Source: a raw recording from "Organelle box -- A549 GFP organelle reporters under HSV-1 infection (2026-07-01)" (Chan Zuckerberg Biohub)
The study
Live human lung adenocarcinoma cells (A549), each well carrying one GFP-tagged organelle marker, are left uninfected or infected with mCherry-tagged herpes simplex virus 1 at MOI 3 and filmed on a spinning-disk confocal. The collection records organelles, cell structure, DNA and virus signal together over time.

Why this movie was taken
It is one of 9 uninfected control fields (well A1) for the NPM1 marker, to set beside 16 infected fields (well B1). No virus was added here. Four panels show one field: top left, GFP-NPM1, a nucleolus marker (maximum projection, which may not span the whole cell depth); top right, label-free phase, one plane; bottom left, the virus's mCherry channel, one plane; bottom right, Hoechst (DNA), one plane. There are 7 frames, 3 h apart, at 0 to 18 h after virus was added to the infected wells; cells can move, divide or detach unseen between frames. Scale 0.351 µm per pixel. Contrast is fixed, gamma 0.7 for fluorescence, and the brightest parts can saturate. Bleaching, drift and focus are uncorrected. Fields of one well may overlap and are not independent replicates.

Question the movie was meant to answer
Without virus, what do the NPM1 signal, nuclei and cells do over 18 h, as a baseline for the infected wells?

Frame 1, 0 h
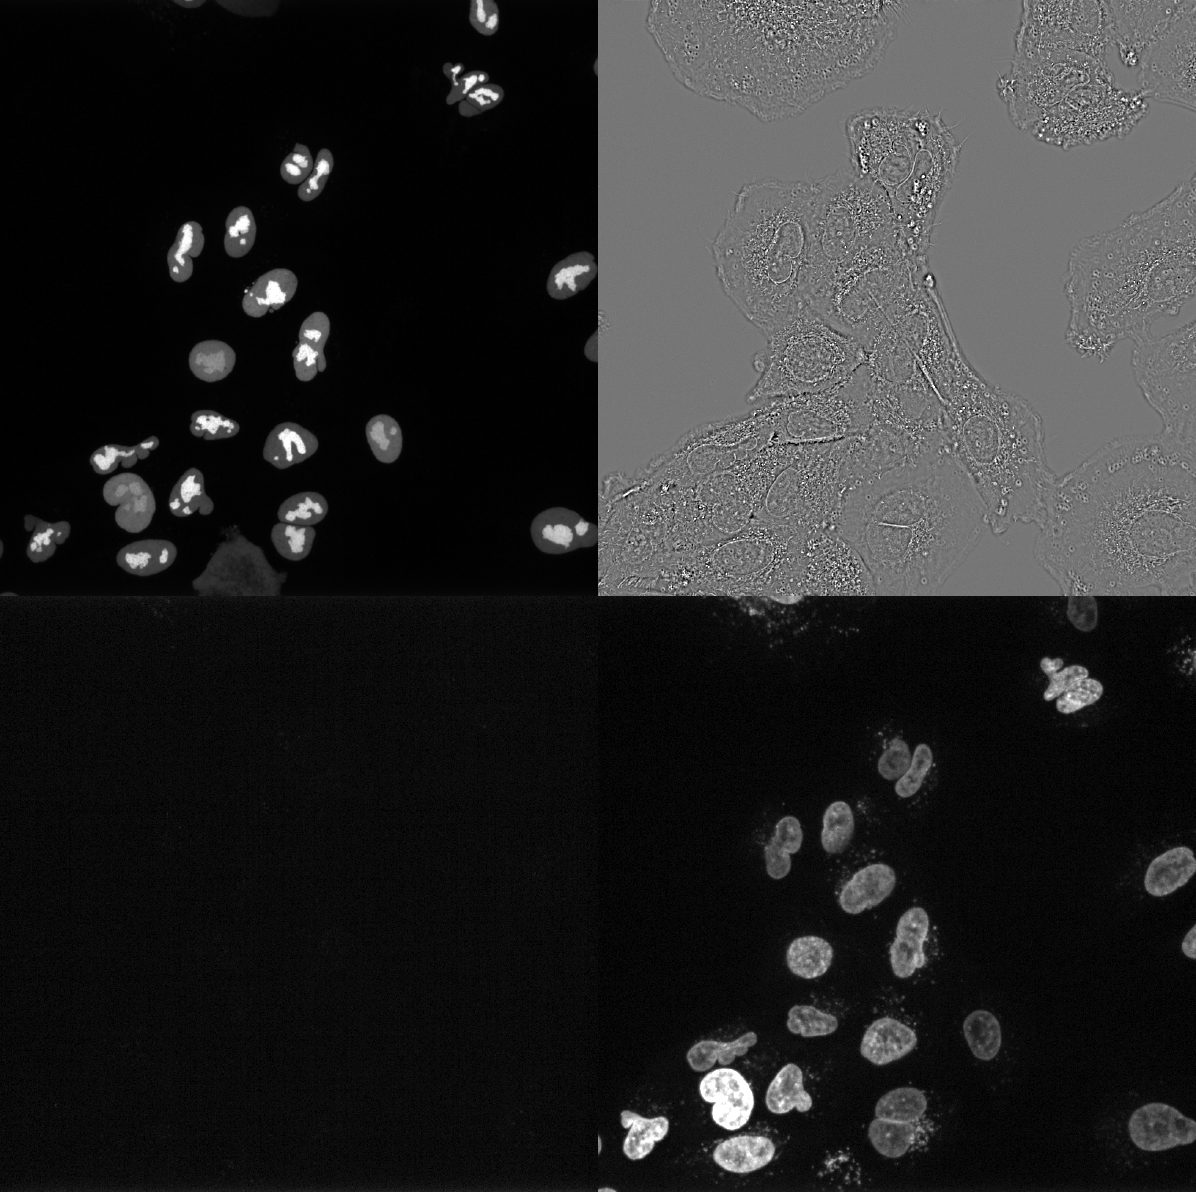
These A549 cells are in interphase and making ribosomes: in most nuclei GFP-NPM1 is packed into one to a few large, irregular nucleoli, with a dimmer pool in the nucleoplasm. NPM1 is known from other work to organise the nucleolus's outer granular layer, where ribosomal subunits mature, and it exchanges constantly with the nucleoplasm, so its distribution reports nucleolar integrity. It disperses at mitosis and under some stresses. HSV-1 is known to redistribute NPM1 (PMC3019417), so this virus-free field shows how much change occurs without it; the empty mCherry channel fits that.

The flat, spread cells form a loose patch with open space to move into. Hoechst shows no condensed mitotic chromosomes. Many nuclei are lobed, pinched or closely paired, perhaps from earlier faulty divisions, and the nucleoli bend to follow those lobes. The cells are not uniform: three nuclei have much fainter nucleoli, yet their nucleoplasmic NPM1 is as bright as or brighter than in most others, so they hold less NPM1 in nucleoli rather than simply making less reporter. One cell at the lower edge carries weak GFP across its body with no clear nucleus, perhaps a cell with mislocalised reporter or one that is unhealthy. A second GFP-filled body, smooth-edged, is too cropped at the upper edge to tell whether it is similar or in mitosis. Hoechst specks outside nuclei may be dye in lysosomes or cytoplasmic DNA.

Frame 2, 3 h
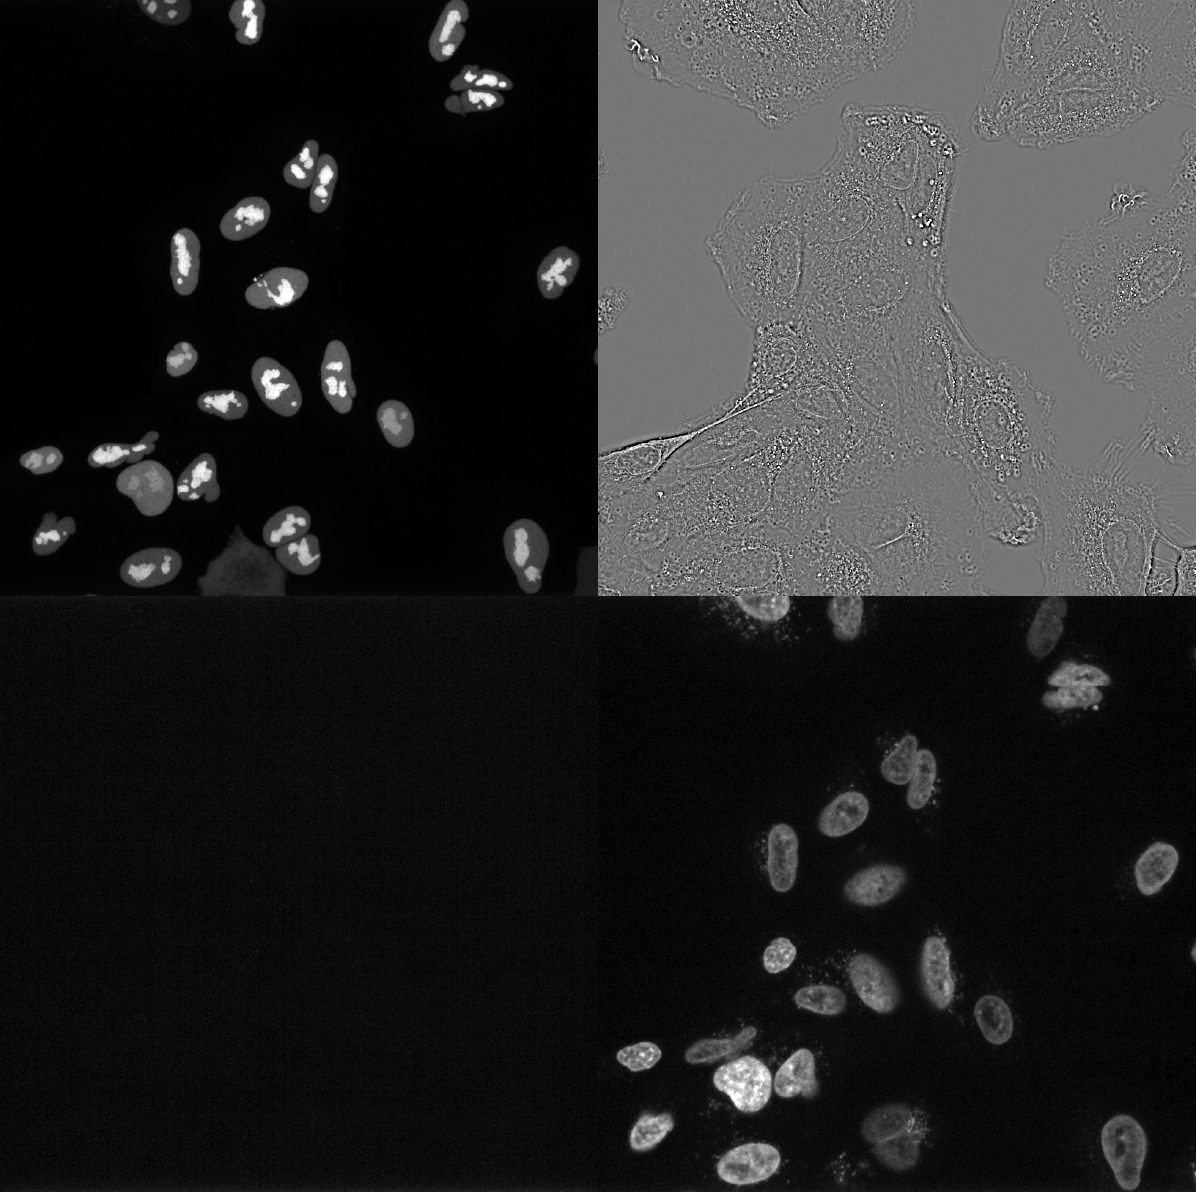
One cell has probably divided. The faint-nucleolus nucleus with coarsely mottled DNA is gone, and two small, compact nuclei, each about half its area and with similarly weak GFP, now lie about 60 µm apart, with a taut cellular strand running between their cell bodies in phase. That mottling may have been early prophase, which would also fit its weakly concentrated NPM1. Mitosis itself fell between frames. NPM1 is known to disperse in mitosis and return to nucleoli as they reassemble; both presumed daughters already have nucleoli, about twice as bright as their nucleoplasm and more concentrated than in the parent.

Elsewhere NPM1 stays nucleolar, while nucleoli change outline as nuclei turn and reshape, as expected of liquid-like bodies. Several pinched or indented nuclei have smoothed or opened out, so some lobing is reversible deformation, probably from cytoskeletal forces or cell spreading, rather than a fixed legacy of faulty division. Three close nuclear pairs persist, near the upper right, upper centre and lower centre; each could be a binucleate cell or two adjoining cells.

The cell with body-wide GFP at the lower edge remains spread at almost the same brightness. Another GFP-filled cell body is cut by the lower right corner, with thin strands to its neighbours in phase, and is too cropped to identify. The mCherry channel stays empty.

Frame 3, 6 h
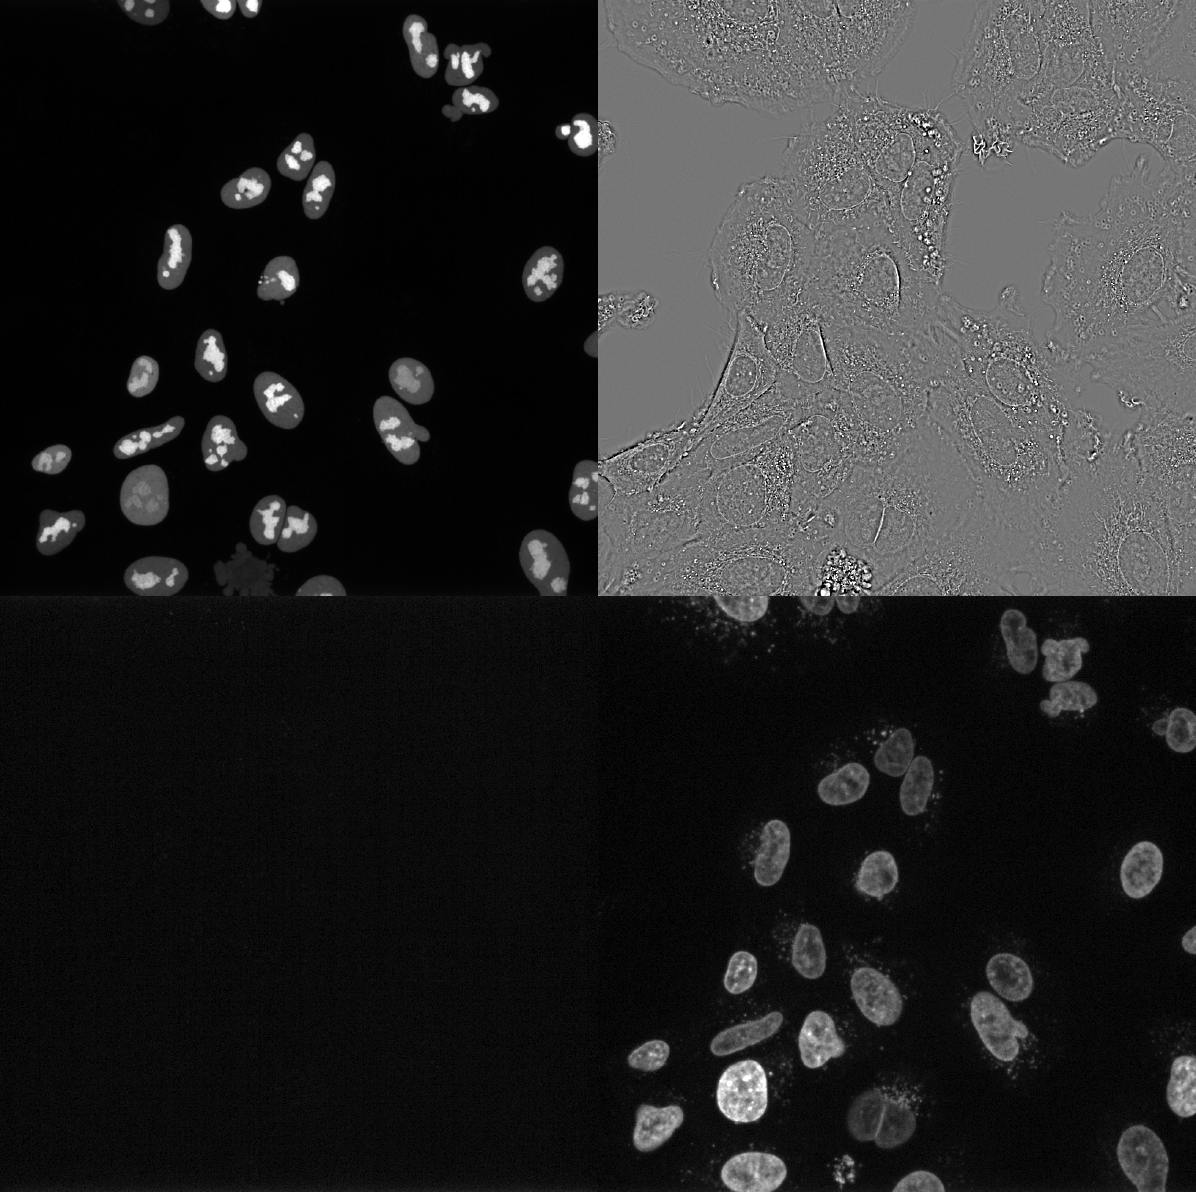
The cell with body-wide GFP at the lower edge has probably died: its spread body has collapsed into a small, slightly dimmer mass with a knobbly, blebbed outline, granular in phase. Blebbing and shrinkage suggest apoptosis, though detachment or membrane leakage can't be excluded. It was still spread 3 h earlier, so the collapse fitted within one interval. Its Hoechst specks have clustered; because no intact nucleus was visible before, they may be gathered lysosomal dye rather than a newly fragmented nucleus. One such death belongs in the virus-free baseline.

The presumed daughter nearer the division site has a nucleus about a quarter larger in area and more elongated, fitting G1 growth; its sister's nucleus has not yet grown, and nucleolar area has hardly changed in either. Elsewhere NPM1 stays nucleolar while cells crawl: one nucleus travelled about 28 µm with its side lobe now more prominent. The two nuclei of the upper right pair have moved to about 14 µm apart and one is strongly lobed, while the upper central pair has smoothed, so deformation runs both ways. A cell newly in view has NPM1 in a small nuclear outpocketing or micronucleus. mCherry remains empty.

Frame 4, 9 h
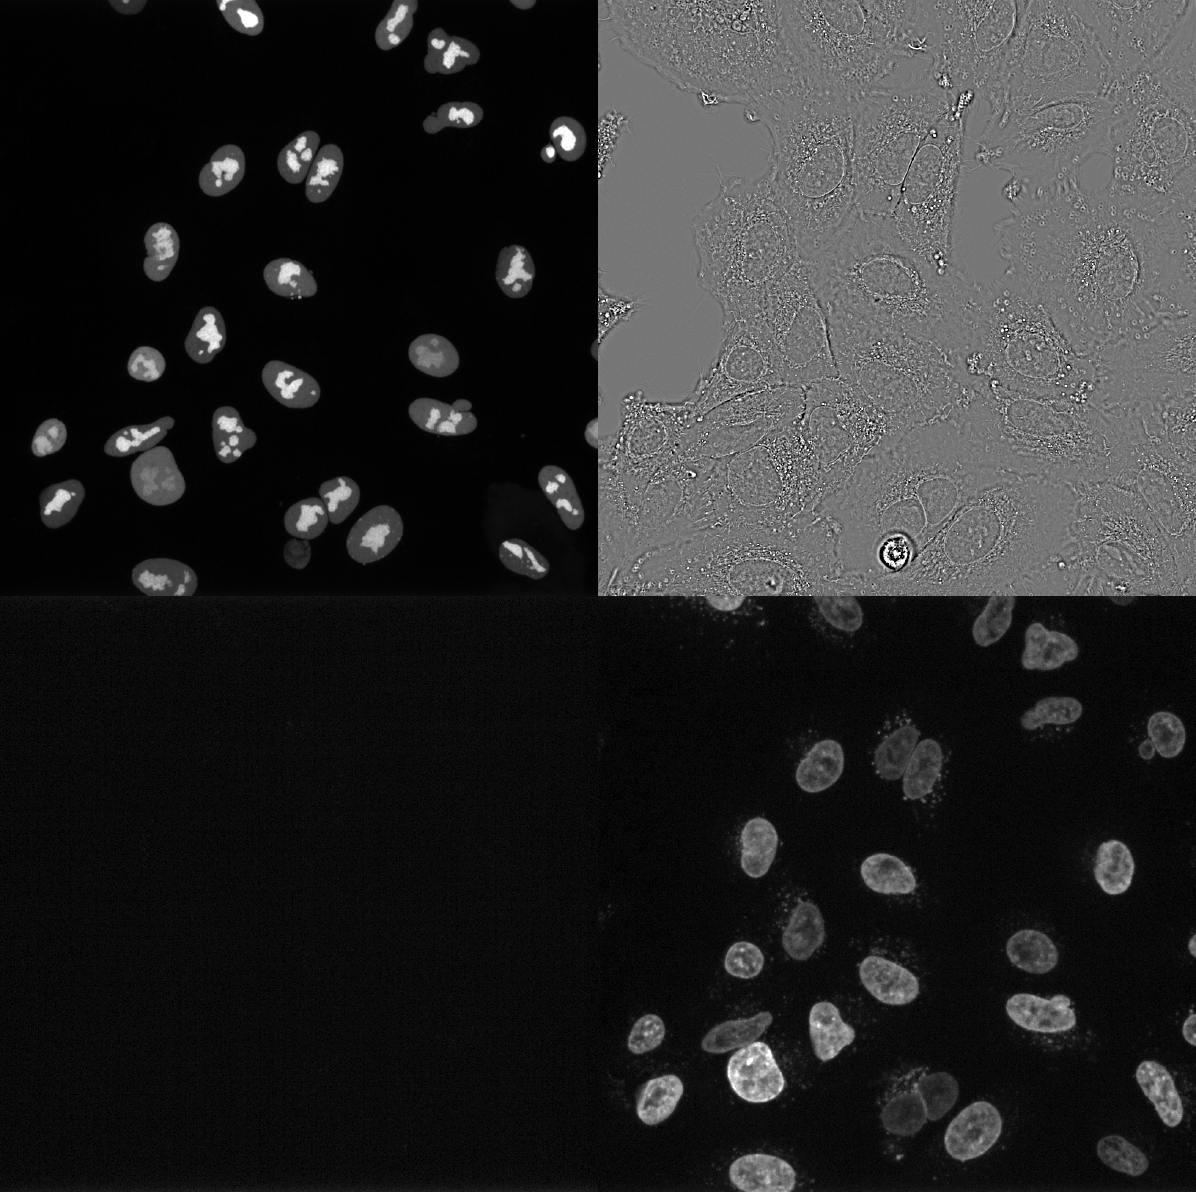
A second cell has probably divided, near the lower right edge. The large nucleus there has been replaced by one of half its area (about 285 to 140 µm²) and a little over half its GFP, with streak-like nucleoli and a faint GFP haze across its cytoplasm. That fits a new daughter still reimporting NPM1, with its sister outside the field; nuclear envelope rupture would explain the haze but not the halving.

The dying cell appears to have reached its end stage: its blebbed mass is gone, and a round, refractile body about 10 µm wide with weak GFP now sits against the lower nuclear pair, with only faint Hoechst specks. This is probably its condensed remnant, either resting on the neighbour or engulfed by it; one optical plane can't tell which.

The small NPM1-rich body at the right edge now lies apart from its nucleus and contains DNA, favouring a micronucleus over an outpocketing. The upper right nuclei are about 22 µm apart, weakening a binucleate reading, and phase shows a border between the upper central pair, probably two adjoining cells. One nucleus at the left has paler nucleoli and more nucleoplasmic NPM1, possibly nearing mitosis; elsewhere NPM1 stays nucleolar. The first presumed daughters' nuclei are still enlarging, the nearer one now rounder. Cells have spread into much of the gap between groups. mCherry remains empty.

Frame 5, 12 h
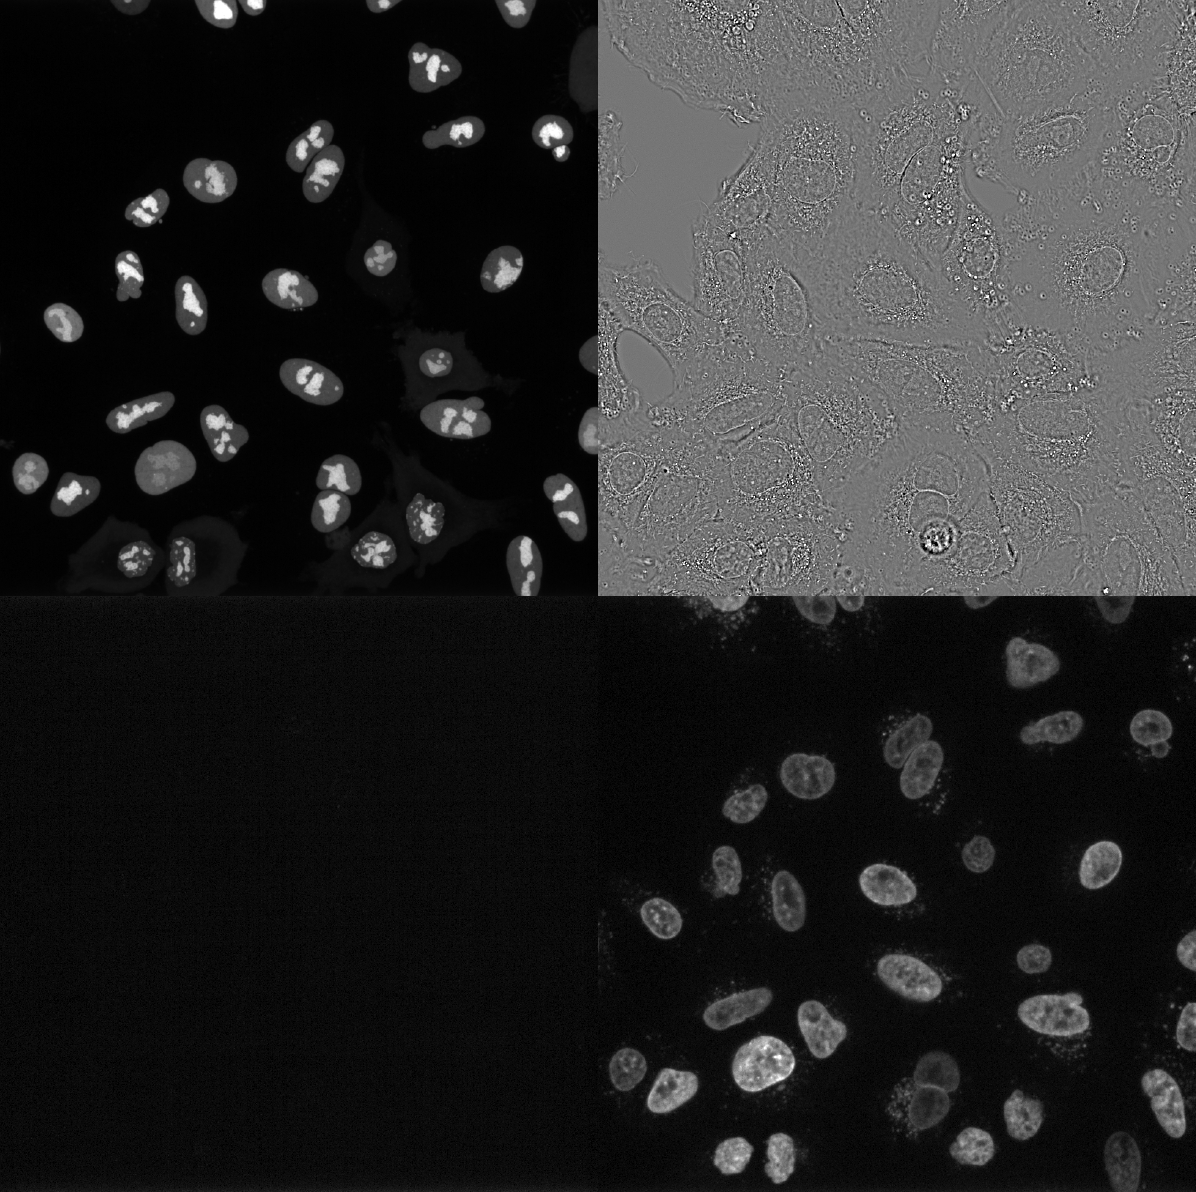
Several cells have probably divided, and their daughters are in early G1, rebuilding nucleoli. Three nuclei present at 9 h are replaced by pairs of smaller ones: two pairs along the lower edge and a pair with fainter nucleoli to the right of centre. These daughters carry a faint GFP haze across spread cytoplasm, probably NPM1 released in mitosis and not yet reimported. The lower pairs have lumpy nuclei with scattered NPM1 foci beside larger nucleoli, consistent with prenucleolar material still coalescing. A fourth probable pair, left of centre, lacks haze, so it may have divided earlier in the interval; it replaces the nucleus whose nucleoli had paled at 9 h, which fits NPM1 leaving nucleoli as mitosis approached.

The hazy daughter near the lower right edge has recovered within 3 h: its nucleus has grown from about 140 to 190 µm², with compact nucleoli and no haze.

At the upper right edge a smooth-edged cell body is filled with GFP and fringed by fine retraction-like fibres. It may be in mitosis, but its chromosomes are not in view, so a damaged cell is also possible.

Other nuclei keep NPM1 nucleolar, the death remnant persists, and mCherry remains empty. Cytoplasmic NPM1 can therefore arise without virus.

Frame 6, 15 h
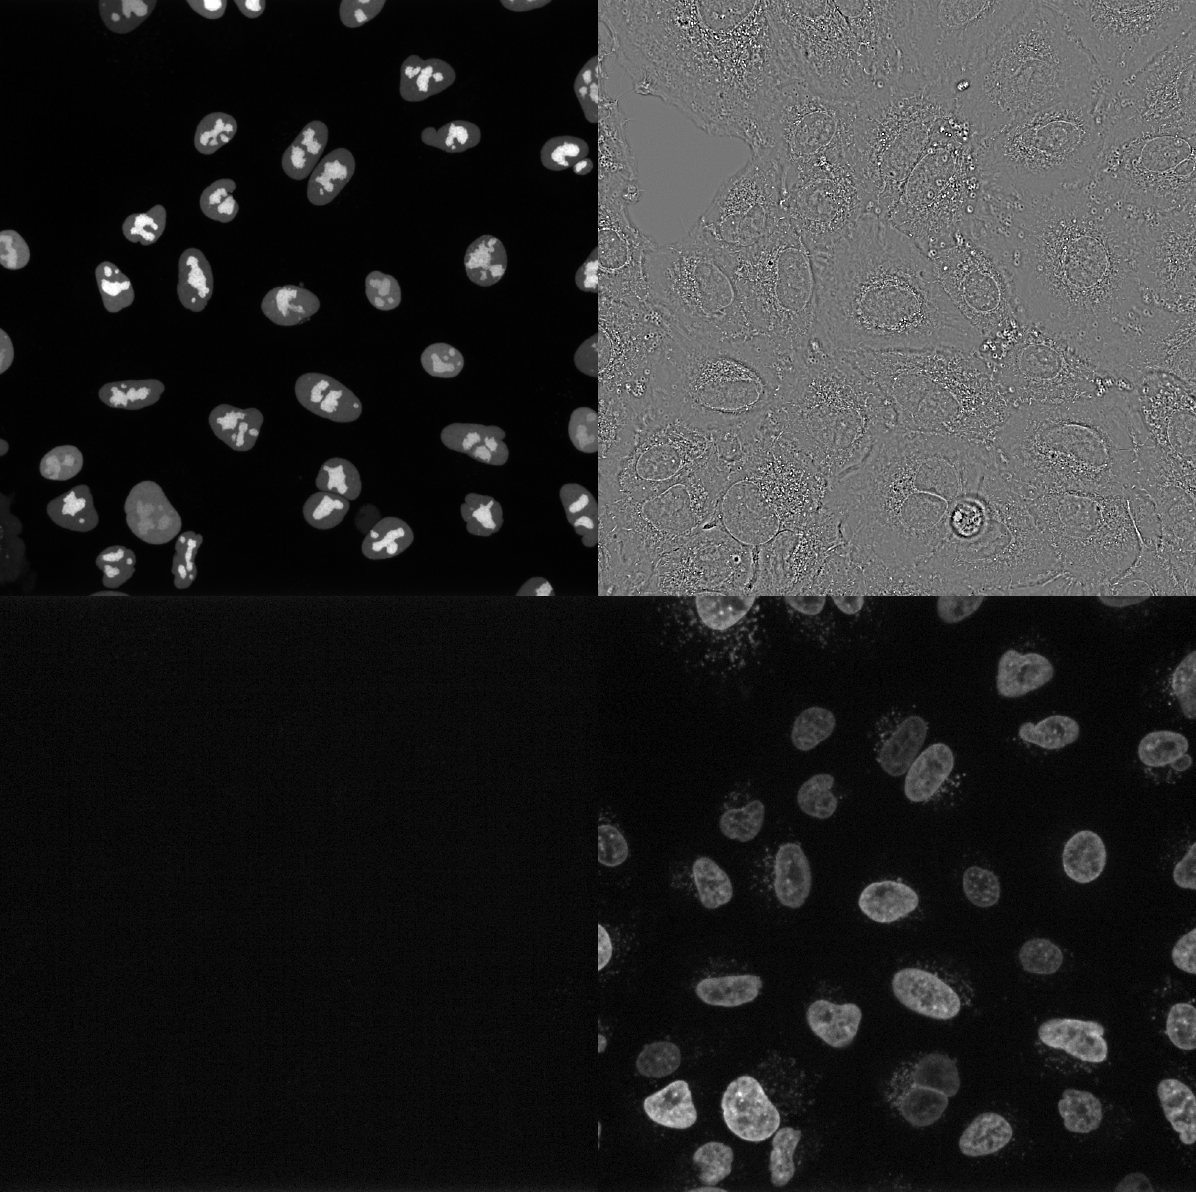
The daughters from the last interval have largely rebuilt their nucleoli. The cytoplasmic GFP haze is gone from all three recently divided pairs, and the scattered foci in the two lower pairs have given way to a few compact nucleoli. This supports NPM1 reimport and prenucleolar material coalescing, rather than lasting leakage or stress. The pair with fainter nucleoli also has larger nuclei, fitting early G1 growth, and in the lower central pair one daughter has crawled about 20 µm, leaving the sisters about 34 µm apart.

Another cell has probably divided: the large round nucleus in the upper left is replaced by two smaller ones about 24 µm apart, already with compact nucleoli and no haze. Division and recovery can therefore both fit between two frames, so haze counts underestimate divisions. A nucleus right of centre now has frayed nucleoli and more nucleoplasmic NPM1, as the left-hand parent did before dividing, so it may be nearing mitosis.

Cells have closed the small oval gap at the left. The death remnant has moved about 13 µm and now lies between the lower nuclear pair and the nucleus of a new daughter. A faint GFP-filled cell body at the lower left edge is too cropped to identify. mCherry remains empty.

